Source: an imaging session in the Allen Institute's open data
# Cells that wait for a patch to move against its background

In the visual cortex of one mouse, seven neurons barely responded to a small patch of dots drifting toward the tail. Most also ignored a whole screen of dots drifting toward the nose. When the patch moved against that background, they responded strongly. At the same speed, the mirror image of the scene did nothing for them, and neither did the same scene with half its dots moving at random.

Such narrow requirements ran through this recording. Other cells responded only when the patch was alone, only when the dots were sparse, or only after the dots had gone. Three cells in two areas cared most about something off the screen: they were active together when the mouse had been still for a while, and fell silent when it stirred.

## The circuit and the experiment

Motion across the whole retina usually means that the head or body has moved. A small region moving differently from the rest usually means an object. The visual system uses the first signal to steady the eyes and the second to find things. In mice, primary visual cortex (V1) feeds a ring of higher areas, including the anterolateral (AL), anteromedial (AM) and posteromedial (PM) areas. Earlier work found responses to coherent dot motion spread across V1 and its neighbours, and strongest for the lower visual field (Sit and Goard, 2020).

This Allen Institute OpenScope session imaged all four areas at once in an adult male whose excitatory neurons carried the calcium indicator GCaMP6f. Each area was sampled at two depths in layer 2/3, near 150 and 250 micrometres, about nine times a second. There were 636 cell bodies: 188 in V1, 200 in AL, 149 in AM and 99 in PM. Responses are given as the percentage change in fluorescence (ΔF/F), or as firing inferred from it.

The mouse watched 1,989 one-second displays separated by half-second gaps, with no recorded task. Each showed a round patch of moving dots below the centre of the screen, a full background of moving dots, or both. The dots were apparently bright on a dark screen, so a background also added light. Motion ran toward the nose ("forward"), toward the tail ("backward") or, for backgrounds only, upward. The standard patch was about 20 degrees wide and its dots moved at about 19 degrees per second. These angles and directions assume the usual placement of the screen. Successive blocks varied coherence (the share of dots moving together), density, speed and patch size. Twelve minutes of flashed spots ended the session. The mouse walked, slowly, for 15% of the time.

## A few cells need two opposed motions

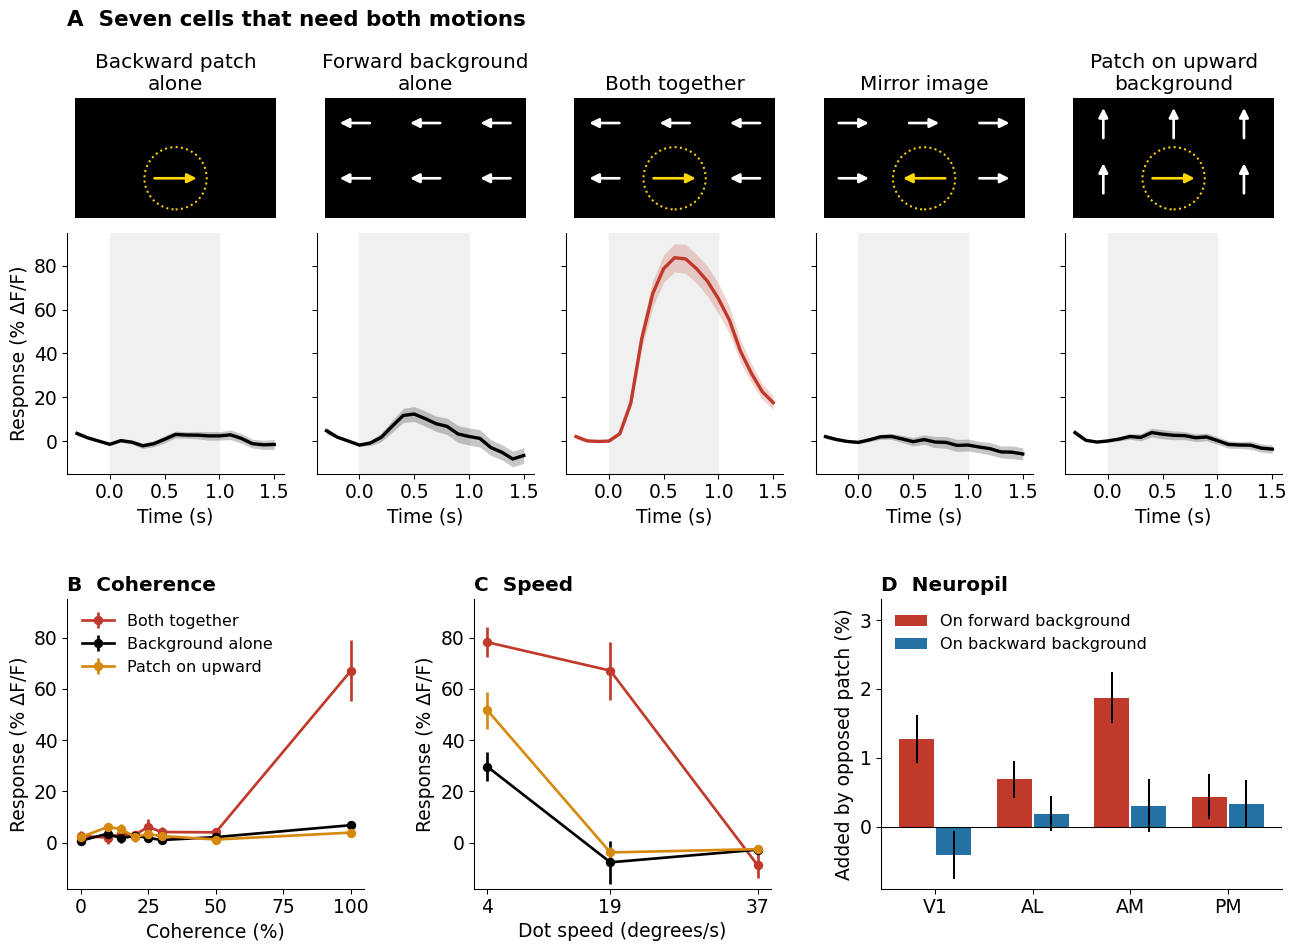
Nine cells, 1.4% of the sample, responded to opposed motion by clearly more than the sum of their responses to its two parts. No cell did so for a patch on an upward background at the standard speed, and none did when responses were shifted in time against the stimuli. Five of the nine lay in AM, two in AL, and one each in V1 and PM.

Seven wanted a backward patch on a forward background (panel A; grey marks the stimulus, and bands and bars show standard errors). They averaged 66% ΔF/F for that combination, against 1% for the patch alone, 7% for the background alone and zero for the mirror image. Single cells responded on 23% to 88% of presentations. The preference held for three other patch sizes that played no part in picking the cells: 55% for their combination and 1% for other displays containing a patch. In three of the seven, including the two most reliable, the brightest signal came from one spot at the rim of the cell body and may belong to a passing dendrite. The weakest barely outdid the tissue around it. The remaining two of the nine preferred the mirror image.

The seven were slow and demanding. They reached half their peak at 0.28 seconds, whereas V1 cells driven by the lone patch did so at 0.17 seconds. At 50% coherence their response was only 4% (panel B), although the population as a whole still signalled background direction well. Sparse dots gave 7%, and doubling the speed abolished the response.

Walking raised the response to 103%, but it was still 55% at rest. The eye followed the background, which speeds up an opposed patch on the retina. Yet a lone patch at twice the speed did not drive these cells, and on ten trials with little net eye movement they responded fully.

The bias toward one arrangement extended beyond these cells. Seven against two could be chance, but the neuropil, the mesh of axons and dendrites between cell bodies, leaned the same way (panel D). In AM, an opposed patch added 1.9% to its signal on a forward background and 0.3% on a backward one, and the bias recurred with denser and with slower dots. In V1 the figures were 1.3% and −0.4%, but that bias was missing at other patch sizes. The difference was uncertain in AL and absent in PM.

One result argues against calling the seven pure detectors of opposition. At 4 degrees per second they lost much of their selectivity (panel C). They gave 78% to their favourite display, but also 52% to a patch on an upward background and 30% to the forward background alone. They may be tuned to a limited range of relative speed, or to slow motion in general. The patch also never moved with the background, so a response to the edge where background dots disappear cannot be excluded.

A similar computation is known in the mouse superior colliculus, where excitatory neurons are suppressed by a surround moving with the centre and boosted by one moving against it (Barchini and colleagues, 2018). The cortical cells might inherit such a signal through the thalamus. Alternatively, they might sum two direction-selective inputs that cross threshold only together. Both are guesses, though a high threshold would explain the collapse at 50% coherence.

## V1 cells that see the lone patch lose it in a crowd

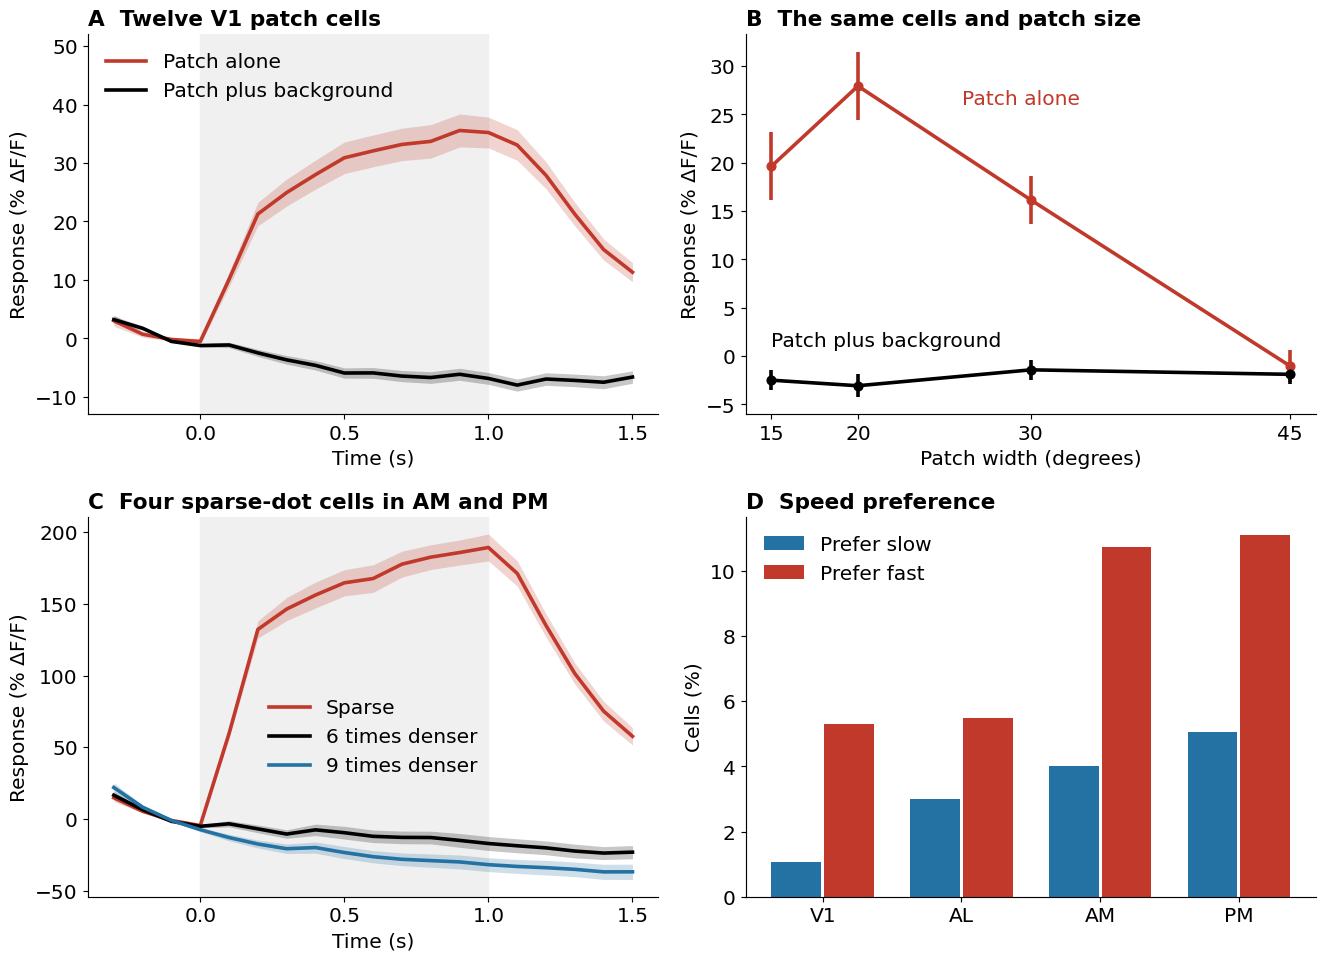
Twelve V1 cells responded to the patch alone, and they behaved in the opposite way. On later trials, separate from those that identified them, they averaged 31% ΔF/F, about half of it from one strong cell. Adding a background removed 98% of their inferred firing (panel A; dips below zero reflect calcium fading from earlier trials). The background's direction did not matter. Completely incoherent dots removed 96%, and even the sparsest background removed 76%. Widening the patch had the same effect: the response peaked at 20 degrees and was gone at 45 (panel B).

This is the signature of surround suppression, in which stimulation around a cell's receptive field cancels the response to its centre. It was complete within 0.2 seconds, before the pupil had reacted to the extra light, and it remained at 92% during walking. Other work attributes such suppression in layer 2/3 partly to somatostatin interneurons, which pool activity over a wide area (Adesnik and colleagues, 2012). Inhibition that pools all directions would fit these cells, although suppression could already begin in the retina or thalamus.

These cells reported that something small was present, but said little about where it was heading. No single cell in any area reliably told a forward lone patch from a backward one. The population carried a weak signal. On a scale where 0.5 is chance and 1 is perfect, it was near chance for the standard patch, but its inferred firing scored 0.73 with all speeds, densities and sizes pooled. Background direction scored 1.0. Placement may explain part of this gap. The average V1 response kept growing with patch size, so many receptive fields probably lay outside the standard patch.

The same patch was thus carried by largely different cells depending on what surrounded it.

## Medial areas hold specialists for sparse dots

Dot density could switch a cell on or off. Forty-seven cells preferred the sparsest background and 33 the densest. Cells preferring sparse dots occurred in every area, 20 of them in V1, but the four most striking lay in the upper planes of AM and PM (panel C above). They responded on 67% to 99% of the 91 trials with a sparse background, whatever its direction, and on only 1% to 3% of all other trials. Their mean responses ranged from 72% to 321% ΔF/F. Six times as many dots gave no response. Without that one stimulus, these would have passed for nearly silent neurons.

They may collect input over a large region while each input is suppressed by nearby dots, so that scattered small objects are ideal. That is a guess. Sparse dots also made the screen dimmer, and the session cannot separate spacing from brightness.

Speed preferences did not follow the usual map. AL is generally found to prefer fast motion and PM slow motion (Han, Vermaercke and Bonin, 2022). Here, cells preferring 37 to 4 degrees per second outnumbered the reverse in every area (panel D): by 10 to 2 in V1, 11 to 6 in AL, 16 to 6 in AM and 11 to 5 in PM. Inferred firing gave a more even split, and again no sign of the usual map. Three speeds of one dot pattern are a narrow test, and all may have been slow by AL's standards.

## The eye reads weak motion at least as well as the imaged cortex

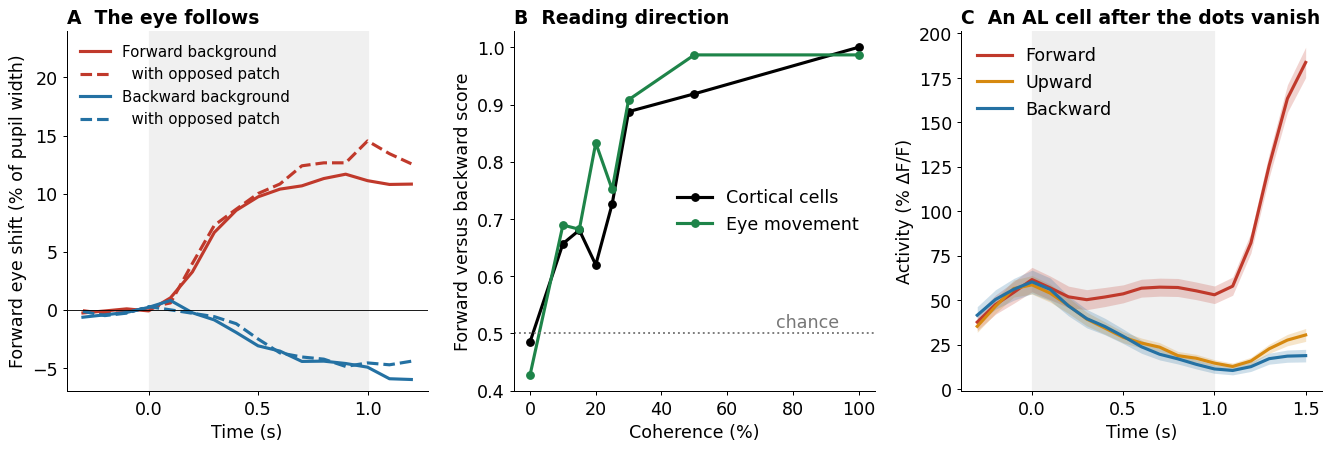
The background pulled the eye along within about 0.2 seconds. This is the optokinetic reflex, which steadies the retinal image. The pull was lopsided (panel A). In one second, forward motion shifted the pupil by 11% of its own width and backward motion by under 5%. Upward motion also shifted it backward, by 3%, so true backward following may be weaker still. An opposed patch did not weaken the pull, so the reflex followed the scene while the opposed-motion cells signalled the exception within it.

Cortex and eye were both sensitive to weak motion (panel B). At 10% to 15% coherence, the eye's movement already told forward from backward with a score of 0.68. The cortical population scored between 0.6 and 0.7, at the edge of what these trials can separate from chance. At 30% coherence both were clear, with 0.89 for cortex and 0.91 for the eye.

The reflex is known to run through direction-selective retinal cells and brainstem nuclei that favour forward motion, and cortical cells projecting to those nuclei share the bias (Liu and colleagues, 2023). The similar sensitivity here could reflect a common retinal source. It does not show that cortex steers the eye. Since the eye moved differently for the two directions, part of the cortical signal could even be a consequence of that movement.

## One display leaves traces in the next

Forty-three cells became active when the dots disappeared, compared with 110 that responded clearly while the dots were on. Only a handful met both standards, though slowly fading calcium would hide some overlap. Some responses in the gap depended on what had just been shown. One AL cell rose by 102% after forward motion and by 6% after backward motion (panel C above). An AM cell did the reverse, with 4% and 40%. Rebound from direction-selective inhibition could produce such responses, but it fits the AL cell poorly, since it was backward and upward motion that silenced it. Its response was larger after larger eye movements, so a signal related to gaze is another candidate.

In some cells, a background also weakened the response to the next one. Inferred firing at onset was 29% lower in V1 after a background than after a lone patch, and 28% lower in AL. The drop was smaller in AM and undetectable in PM. It was far from general: three strongly driven cells in V1 and three in AL carried nearly all of their area's net loss. One V1 cell fell from 99% to 22% ΔF/F. Across the four areas, 32 cells were reliably weakened and 11 strengthened.

Little of this looks like fatigue of motion detectors. Forty-one direction-selective cells responded no less after their preferred direction than after the opposite one. Backgrounds constricted the pupil by about 15%, but that does not explain it either. With pupil size and walking accounted for, the drop was still 26% in V1 and 17% in AL. Adaptation to light or contrast, in the retina or further along the pathway, is a plausible cause.

## Three cells in two areas mark rest together

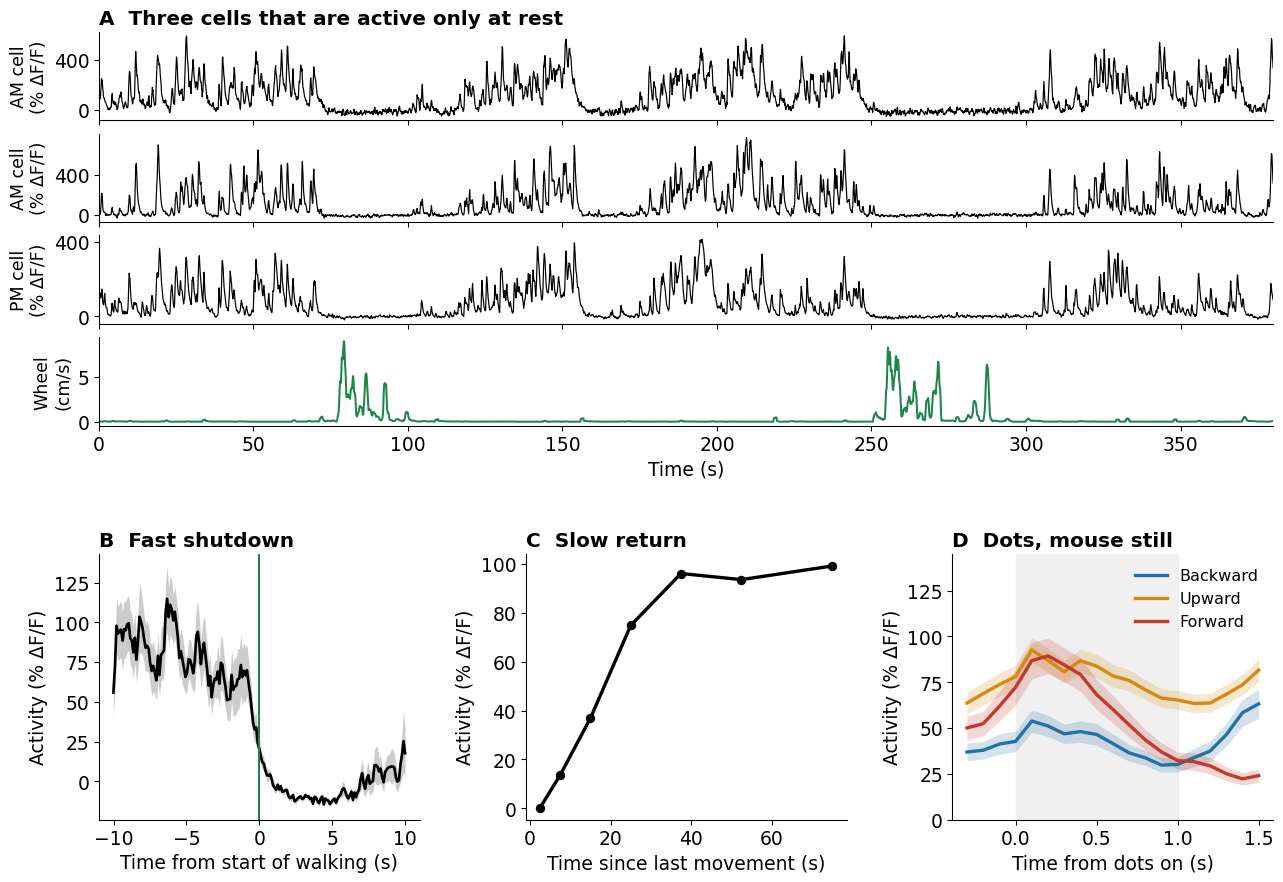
The tightest coupling between areas had little to do with dots. Two cells in upper AM, about 130 micrometres apart, and one in upper PM rose and fell almost as one (panel A). During the flashed spots their correlations were 0.80 to 0.86. The typical correlation between cells in different areas was 0.02, and 999 pairs in 1,000 fell below about 0.26.

All three ranked among the 14 most active cells, yet their inferred firing fell by 99% during walking. They shut down within about a second of the first step (panel B) and came back slowly (panel C). Their signal averaged zero for five seconds after movement ended, 37% ΔF/F after 10 to 20 seconds, and 96% after 30 to 45 seconds. They were most active when the pupil was small, with a correlation of −0.77 under the steadier light of the flashed spots.

Movement of the brain is an unlikely explanation. The surrounding neuropil changed by less than 2% during walking, and the silence long outlasted the steps. The three were separate cell bodies whose individual peaks differed, and they stayed correlated during long stretches of stillness.

Forward motion seemed to rouse the animal. Even when the wheel stayed still, a forward background cut the trio's signal from 59% to 25% (panel D). A backward background caused only a passing dip and an upward one no lasting change, and the contrast survived allowance for their different starting levels. A resting mouse also began to walk after 10% of coherent forward backgrounds, against 2% of the others. Forward flow is what a mouse would see if it were sliding backward, which might be why.

Acetylcholine and noradrenaline inputs to cortex track pupil size, and the acetylcholine signal stays high during locomotion (Reimer and colleagues, 2016). A shared input of that kind could hold these cells down. Their behaviour also resembles that of rare long-range inhibitory neurons, called Sst-Chodl cells, which are active together at low arousal and mostly silent at high arousal (Ratliff and colleagues, 2026). This mouse should express its indicator in excitatory cells, however. The three could be an unusual excitatory type or stray labelling, and their identity is unknown.

## Most cells stayed out of it

Activity was sparse. The median cell produced 0.6 clear calcium transients a minute. A typical transient reached about 63% ΔF/F and lasted half a second at half its height. The busiest tenth of the cells produced 49% of all transients. Isolated spikes often escape this indicator, so these rates are lower limits on firing.

Only 199 cells, 31%, distinguished among the dot displays. In all, 394 cells, 62%, showed neither such a preference nor a clear response to the dots appearing or disappearing. That share was highest in AL, at 75%, and lowest in V1, at 53%.

Few of these cells were silent. Only 57 produced fewer than five transients in the hour. Among the 394, 116 changed their inferred firing with walking, and 71 were more than three times as active during the flashed spots as during the dots.

The specialists suggest an explanation, though one session cannot prove it. Strong inhibition and high thresholds may leave each layer 2/3 cell responsive to a small range of scenes. Several of the most reliable cells here depended on a single density or a single pairing of directions. Many of their unresponsive neighbours may have requirements just as strict, which this hour of dots did not meet.

